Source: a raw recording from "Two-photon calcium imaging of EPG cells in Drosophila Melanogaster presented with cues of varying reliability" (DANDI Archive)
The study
The authors image EPG neurons, the head-direction (compass) cells of the Drosophila central complex, in flies walking on an air-supported ball with a visual stripe and/or wind as direction cues. They ask how cue reliability shapes the head-direction signal, and how cues are combined and learned.

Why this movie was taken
It is one of many recordings, not selected for what it shows, and may be uneventful. A head-fixed adult female (fly 63, 60D05/GCaMP7f) sees a bright stripe rotating in open loop, independent of its turns; stripe speed, direction and position are not in the file. Two-photon imaging of the protocerebral bridge, which runs across the frame; each half maps the full circle of directions. GCaMP7f brightens with calcium. Top: fluorescence, mean of 12 planes, so depth is lost. Bottom: rise above each pixel's 20th percentile in this clip; leftover brain movement also shows there. 138 frames, 0 to 29.88 s, about 0.22 s apart, two volumes averaged per frame. Rigid in-plane motion correction; bleaching uncorrected; view rotated, possibly mirrored; scale not recorded. Ball heading (listed to 27 s): constant through 18 s, then about 170 degrees of net turning by 27 s.

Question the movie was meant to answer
How is EPG activity distributed along the bridge, and does it change over time while the stripe rotates and the fly is still or turning?

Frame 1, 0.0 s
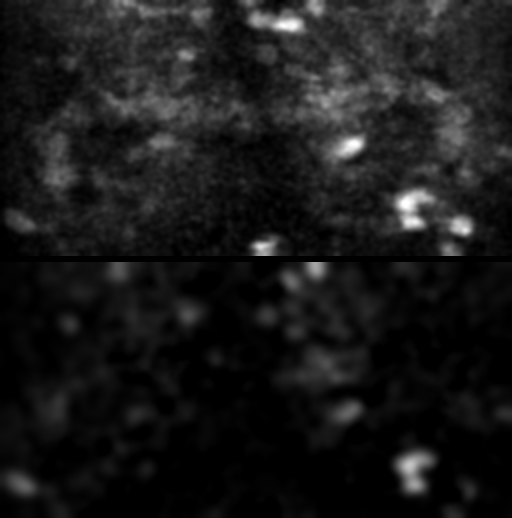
The compass of the fly brain is a ring of EPG neurons. Each has dendrites in a wedge of the ellipsoid body and an axon in one glomerulus of the protocerebral bridge. Recurrent excitation and broad inhibition normally confine activity to one bump on the ring. Because each half of the bridge carries a full copy of the circle, that bump appears there as two matched peaks. In other work, angular-velocity signals move the bump as the fly turns, while visual input through plastic inhibitory ring-neuron synapses ties it to landmarks. Here the stripe rotates regardless of the fly's turns, so the experiment asks whether EPG activity follows the stripe, the fly's own motion, or neither.

At the start the ball heading is constant, so there is no turning to drive the bump. The bridge appears as a dim, arched band, and GCaMP7f is modestly above baseline in the medial part of one half, with a fainter rise near the lateral end of the other. That pairing fits two copies of a single bump, though the rise is weak and one frame cannot establish it. The brighter compact spots outside the arch are probably EPG cell bodies or neurites, and because planes are averaged, I would not read them as heading.

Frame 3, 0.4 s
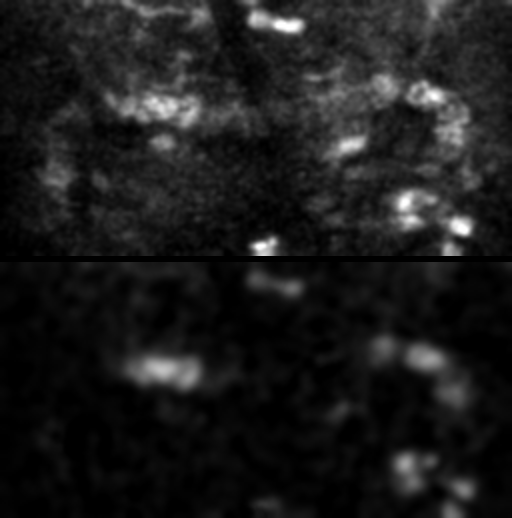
The EPG population is now holding a clear bump in each half of the bridge, with the fly's heading still constant. By 0.2 s GCaMP7f is raised across a few neighbouring glomeruli in the middle-to-medial part of one half and in a chain of glomeruli through the middle and lateral part of the other, while the glomeruli between them stay near baseline. The two patches lie roughly half a bridge apart, as expected for two copies of one compass estimate, and both keep their places through 0.4 s. Recurrent excitation and broad inhibition probably sustain this without turning.

I would not read the sudden onset as the bump igniting. The faint paired rise at 0.0 s lay in other glomeruli of each half, so a weak bump may already have been present and relocated. Spots outside the bridge also appeared and vanished in the same step, so the first frame probably sampled a slightly different depth, and the jump in strength cannot be trusted. Stripe tracking cannot be judged over so short an interval.

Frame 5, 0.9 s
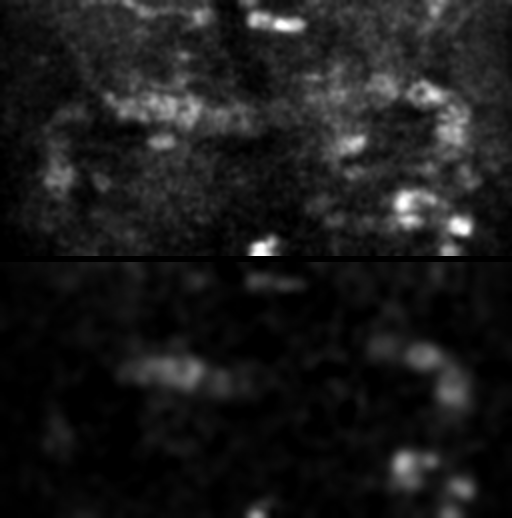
The EPG bump is now weakening and beginning to slide along the bridge, although the ball heading is constant. Over three successive frames GCaMP7f falls in the middle glomeruli of one half while a weaker rise appears in their medial neighbours. In the other half the most medial active glomerulus dims and the balance shifts to the lateral one. One copy thus moves toward the midline and the other away from it, which is the same way along the bridge and what one bump rotating around the ring should produce. The shift is only about one glomerulus.

With no turning recorded, the rotating stripe is a plausible driver, acting through ring-neuron inhibition, but spontaneous drift is possible and stripe position is unknown. The lower peak may reflect activity spreading over more cells or weaker drive. Slight depth movement could dim the signal too, but would not easily produce matched shifts in both halves.

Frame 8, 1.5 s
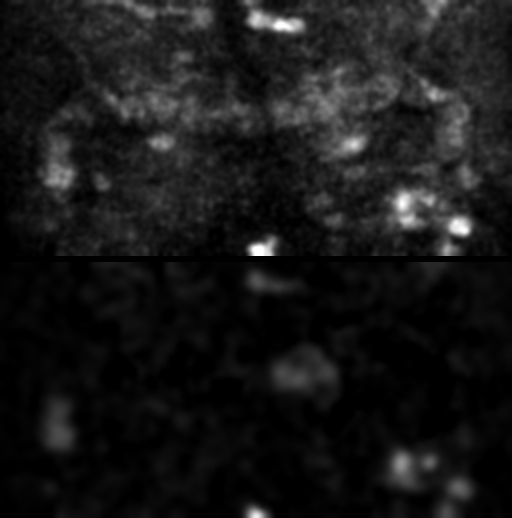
The EPG bump has moved on and wrapped around the ring, still with no recorded turning. By 1.1 s GCaMP7f falls in the formerly active glomeruli of both halves, while a rise strengthens at the lateral end of one half and a faint trail reaches the midline. By 1.3 s the old sites are near baseline and the medial glomeruli of the other half are rising; by 1.5 s both new patches are clearer. The medial and lateral ends of each half represent neighbouring directions, so reaching one end and reappearing at the other is expected from continued rotation in the direction seen earlier, and two matched peaks remain.

The overlap of fading and rising sites, with only weak signal between, also fits a jump blurred by slow calcium decay. The rotating stripe is a plausible driver, but its position is unknown. The weaker peaks probably reflect reduced or less concentrated firing during relocation; the spots outside the bridge stay put, arguing against a large depth shift.

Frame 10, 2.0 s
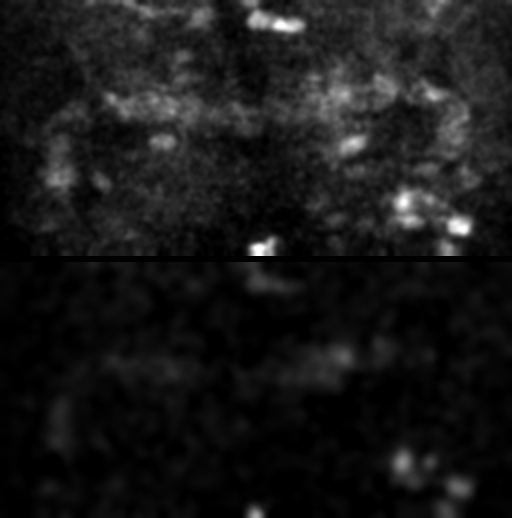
The EPG bump keeps travelling around the ring in the same direction, with the heading still constant. In the half where GCaMP7f had reappeared next to the midline, the rise moves outward to neighbouring glomeruli at 1.7 s. By 2.0 s it peaks about one glomerulus further out, with a weaker patch beyond and a fading trail behind. In the other half, the lateral-end signal fades and a faint, broad rise appears in glomeruli nearer the midline, so both copies again move the same way along the bridge. This favours sustained rotation over the single jump I considered at 1.5 s, although the faint copy does not show a smooth path.

Without turning, the rotating stripe remains a plausible driver, probably by shifting which EPG cells ring neurons inhibit, but spontaneous drift is not excluded. The lower, wider signal at 2.0 s probably mixes newly recruited cells with calcium still decaying in those left behind; a slight focus change may contribute.

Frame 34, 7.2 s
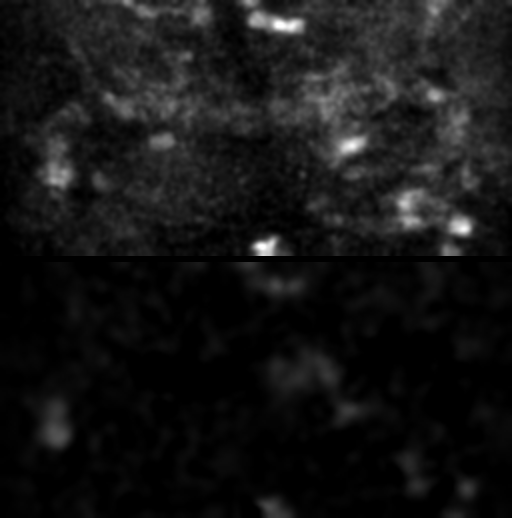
The EPG bump keeps circling in the same direction with the heading constant, and it now repeats at a steady beat. The middle glomeruli of both halves become active again at 2.2, 4.1 and 5.9 s, so nearly three laps of about 1.9 s fit here. In the last, GCaMP7f is raised in the medial glomeruli of one half and the lateral end of the other at 5.2 s. It shifts about one glomerulus by 5.7 s, reaches the middle of both halves by 5.9 s, drifts on until 6.5 s, fades nearly to baseline by 7.0 s, and returns near its starting sites at 7.2 s. Similar fades came near 3.3 and 5.0 s, and each pulse has been weaker than the one before.

This repetition without turning makes spontaneous drift less likely and strengthens the case for the rotating stripe, though its speed is unknown. Within a lap the pace is uneven, so my 2.0 s contrast between steady rotation and jumping was too strict. Perhaps recurrent excitation holds the bump until shifting ring-neuron inhibition displaces it, and visual drive weakens over part of the circle. Fades at the same point of successive laps argue against a chance loss of focus.

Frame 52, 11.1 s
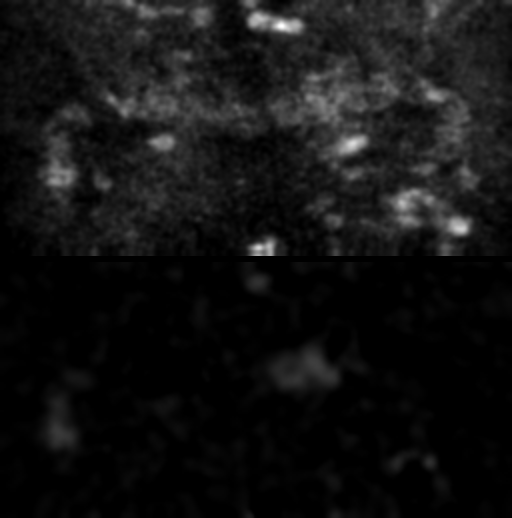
The EPG bump is still repeating its roughly 2 s circuit in the same direction, with the heading constant. Its 7.2 s arrangement, medial glomeruli in one half and the lateral end in the other, returns at 9.2 s and again by 11.1 s. Such regularity without turning favours the rotating stripe over drift, though its period is not given.

The lap is uneven. The bump edges outward at 9.4 s, then moves quickly: by 9.6 s old and new sites are both weakly active, and by 9.8 s GCaMP7f is strong in the middle of one half and more laterally in the other. It creeps on while fading by 10.5 s, is almost gone at 10.7 s, and re-forms at its starting sites from 10.9 s.

A fade also preceded the return at 7.2 s, so the gap recurs at a similar phase. Recurrent excitation therefore probably does not bridge it alone, as I implied earlier; visual input may rebuild the bump, perhaps after the stripe crosses a poorly represented or unseen sector. Subthreshold activity could persist undetected.

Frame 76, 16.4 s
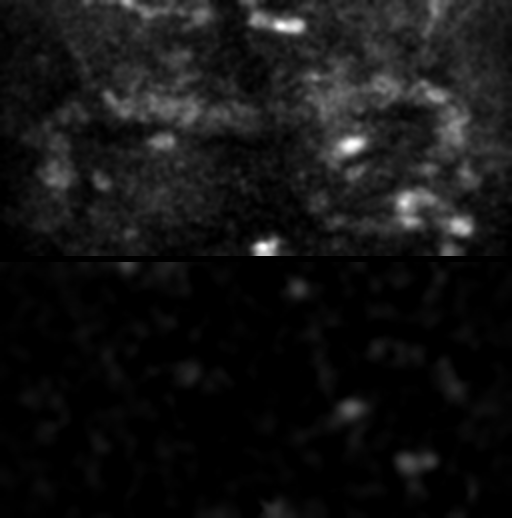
The EPG compass is still in the same regime after more than two further laps: a roughly 2 s circuit, with heading constant. The bump is almost absent at 14.6 s, then re-forms weakly at the 11.1 s sites. By 15.3 s it is diffuse; by 15.7 s GCaMP7f is strong in the middle-to-medial part of the first half and laterally in the other, where it edges outward while fading almost completely by 16.4 s.

Both the mid-lap dip and the end gap recur, so the bump seems to occupy two favoured sectors with a fast transfer between them, rather than rotating evenly. Perhaps ring-neuron inhibition learned at these synapses is uneven around the circle, though slow calcium decay blurs the transfer.

The rise at the starting sites is weaker than at 11.1 s, from weaker drive or bleaching. Compact spots outside the arch stay raised across phases, probably from slow tissue drift, so they do not explain the phase-locked fading.

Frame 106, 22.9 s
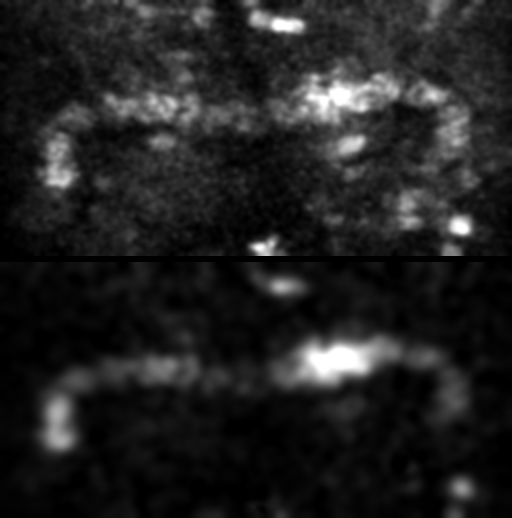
The EPG compass switches abruptly into a stronger, more continuous state just as the fly begins to turn. Through 18.8 s the laps are still weak, with near-silence at 18.3 s. Between 19.0 and 19.2 s, when the heading has moved by only a few degrees, GCaMP7f starts to climb in the second sector and within under a second reaches about three times its recent peak. The first sector follows half a lap later and keeps growing until 22.7 s. The circuit still takes about 1.9 s in the same direction, but from 20.3 s the end-of-lap gap has closed: the second sector stays high to 21.8 s while the first already begins to rise, and at 22.9 s both overlap as the next transfer starts.

About 110 degrees of net turning by 22.9 s is far too slow to explain these laps, so the stripe probably still paces them. Walking or arousal may raise EPG excitability, helping recurrent excitation carry the bump across the gap. In other flies, EPG bump amplitude rises with turning speed, and activating dopamine neurons that are themselves active during turns transiently enlarges it (PMC9729112). An unseen stripe sector alone, my 11.1 s suggestion, no longer suffices, and the recovery argues against bleaching as the main cause of the earlier weakness. Spots close to the bridge do not brighten in the same step, arguing against a depth shift.

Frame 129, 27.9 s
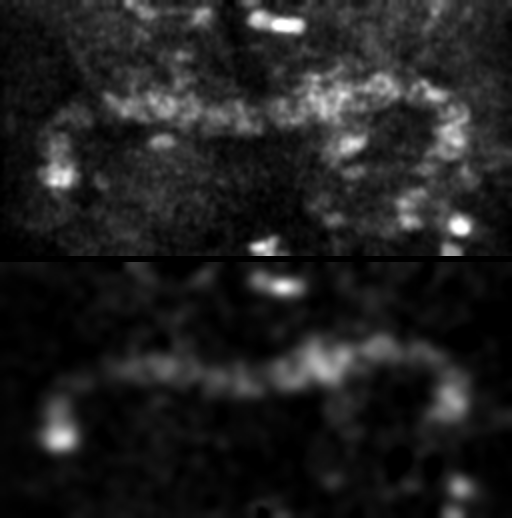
The EPG compass keeps the stronger, nearly gap-free regime: the circuit still takes about 1.9 s in the same direction, and the bump visits the same two favoured sectors. GCaMP7f stays high in the first sector through 26.6 s; by 27.0 s it has passed to the second, where it creeps outward in one half and toward the midline in the other until 27.7 s.

Activity then weakens and broadens, so at 27.9 s both sectors are modestly active as the lap restarts, much as at 26.0 s. This handover replaces the earlier near-silence. Probably the outgoing bump now outlasts the rise of its successor, through higher excitability or better visual drive, though calcium decay exaggerates the overlap.

The turning leaves no mark on the beat. About 60 degrees of net turning in this interval would shift the laps by roughly 0.3 s if the bump also integrated self-motion, but each lap starts within about 0.1 s of the schedule set while heading was constant. This favours stripe pacing, with self-motion overridden or nearly so. Heading is unlisted after 27 s, so walking remains a tentative explanation for the stronger state.

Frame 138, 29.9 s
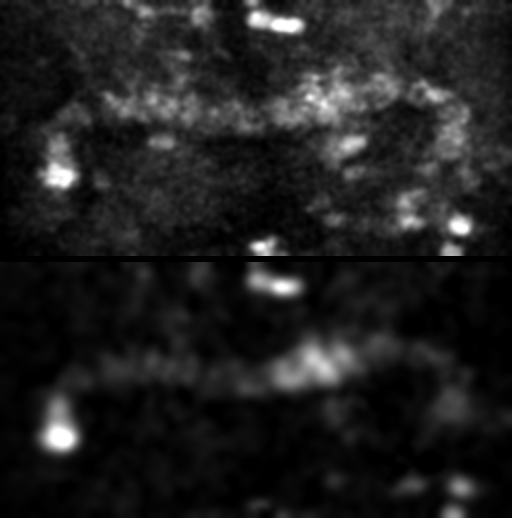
The EPG compass completes another lap of about 1.9 s in the same direction, still without the near-silent gap. At 28.4 s GCaMP7f is concentrated in the first sector, the medial glomeruli of one half and the lateral end of the other, while the second sector is near baseline. The bump edges outward by 28.6 s, passes mostly to the second sector by 28.8 s, and is compact there at 29.2 s. By 29.7 s activity is weaker and spread over both sectors, and by 29.9 s the first again dominates.

The sectors suppress each other unequally. The second falls nearly to baseline while the first dominates, but while the second dominates the lateral end of the first keeps about a third of its peak signal. Broad inhibition would make directions compete in this way, though the remainder may partly be calcium still decaying. Handover probably combines a brief loss of dominance with calcium decay and volume averaging, so two simultaneous bumps are not established.

Across the clip, the regular laps, far faster than the recorded turning, favour stripe pacing. Without stripe position, accurate tracking remains unproven, as does walking as the cause of the stronger late state.

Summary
EPG neurons form a ring in which recurrent excitation and broad inhibition favour one bump of activity, and the bridge carries it as two matched copies. Throughout this clip the bump circled in one direction. The middle of one half shows 16 pulses of GCaMP7f that keep a 1.90 s beat to within 0.1 s, whether or not the fly was turning. The stripe probably paces these laps through ring-neuron inhibition.

Until about 19 s, with heading essentially constant, the bump was weak. It dwelt in two favoured sectors, transferred quickly between them, and from the second lap on nearly vanished at the end of every lap (such as 7.0, 10.7, 14.6 and 16.4 s). Pulses fell by about half over the first 6 s and then held roughly level. Between 19.0 and 19.2 s, at the onset of turning, the second sector began a rise to about three times its recent peak; the first followed and grew over the next two laps. The near-silent gap of about 0.3 to 0.6 s gave way to a slight overlap of the two sectors (22.0, 27.9 and 29.7 s), probably because greater excitability or visual drive let each outgoing bump outlast its successor's rise.

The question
The movie answers this partly. EPG activity is usually concentrated in two matched patches, one per half, that move the same way along the bridge (1.5, 7.2, 28.4 to 29.2 s), though it spreads over both sectors during handovers (22.9, 29.7 s). Laps repeat every 1.9 s while heading is constant, and about 170 degrees of turning over 9 s, which would delay or advance them by 0.9 s if integrated, leaves the beat unmoved. Other recordings support stripe pacing: with the same kind of stimulus this fly's bump circles in about 5.8 s, in opposite directions in two recordings, and two other flies' bumps in about 3.9 and 5.7 s, while a fly with closed-loop wind shows no such laps. Whether the bump accurately tracks the stripe cannot be judged without stripe position, and constant heading does not exclude forward walking.

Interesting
1. Response strength changed abruptly at about 19 s while lap period did not. This fly's two other stripe recordings also grow several-fold around the first turning, one abruptly and one over a few seconds, so chance is unlikely; spots near the bridge do not step, arguing against a depth shift. Walking, arousal or turn-related dopamine, which can enlarge the bump in other flies (PMC9729112), may raise gain without altering visual pacing. I am confident of the step, less so of its cause. Aligning many bout onsets to forward and turning speed, and silencing the dopamine neurons, would test this.

2. The bump dwells, transfers quickly and, in the weak state, fades at a similar phase. The same two sectors dominate in this fly's other two recordings, despite slower laps and a reversed direction, and less so in another fly. That points to an uneven map in this fly, or unevenly bright glomeruli, rather than to stripe speed. The fade could instead mark a poorly seen stripe position. Starting the stripe elsewhere and imaging ring neurons would separate these.

3. The early fall in pulses, mostly in the first 6 s, could reflect visual adaptation, falling arousal or inhibitory plasticity. Background tissue dimmed by only about a tenth, so bleaching is unlikely to be the main cause; a settling of the tissue after the first frame could contribute. Pausing the stripe under continued imaging, while monitoring behaviour, would help distinguish them.

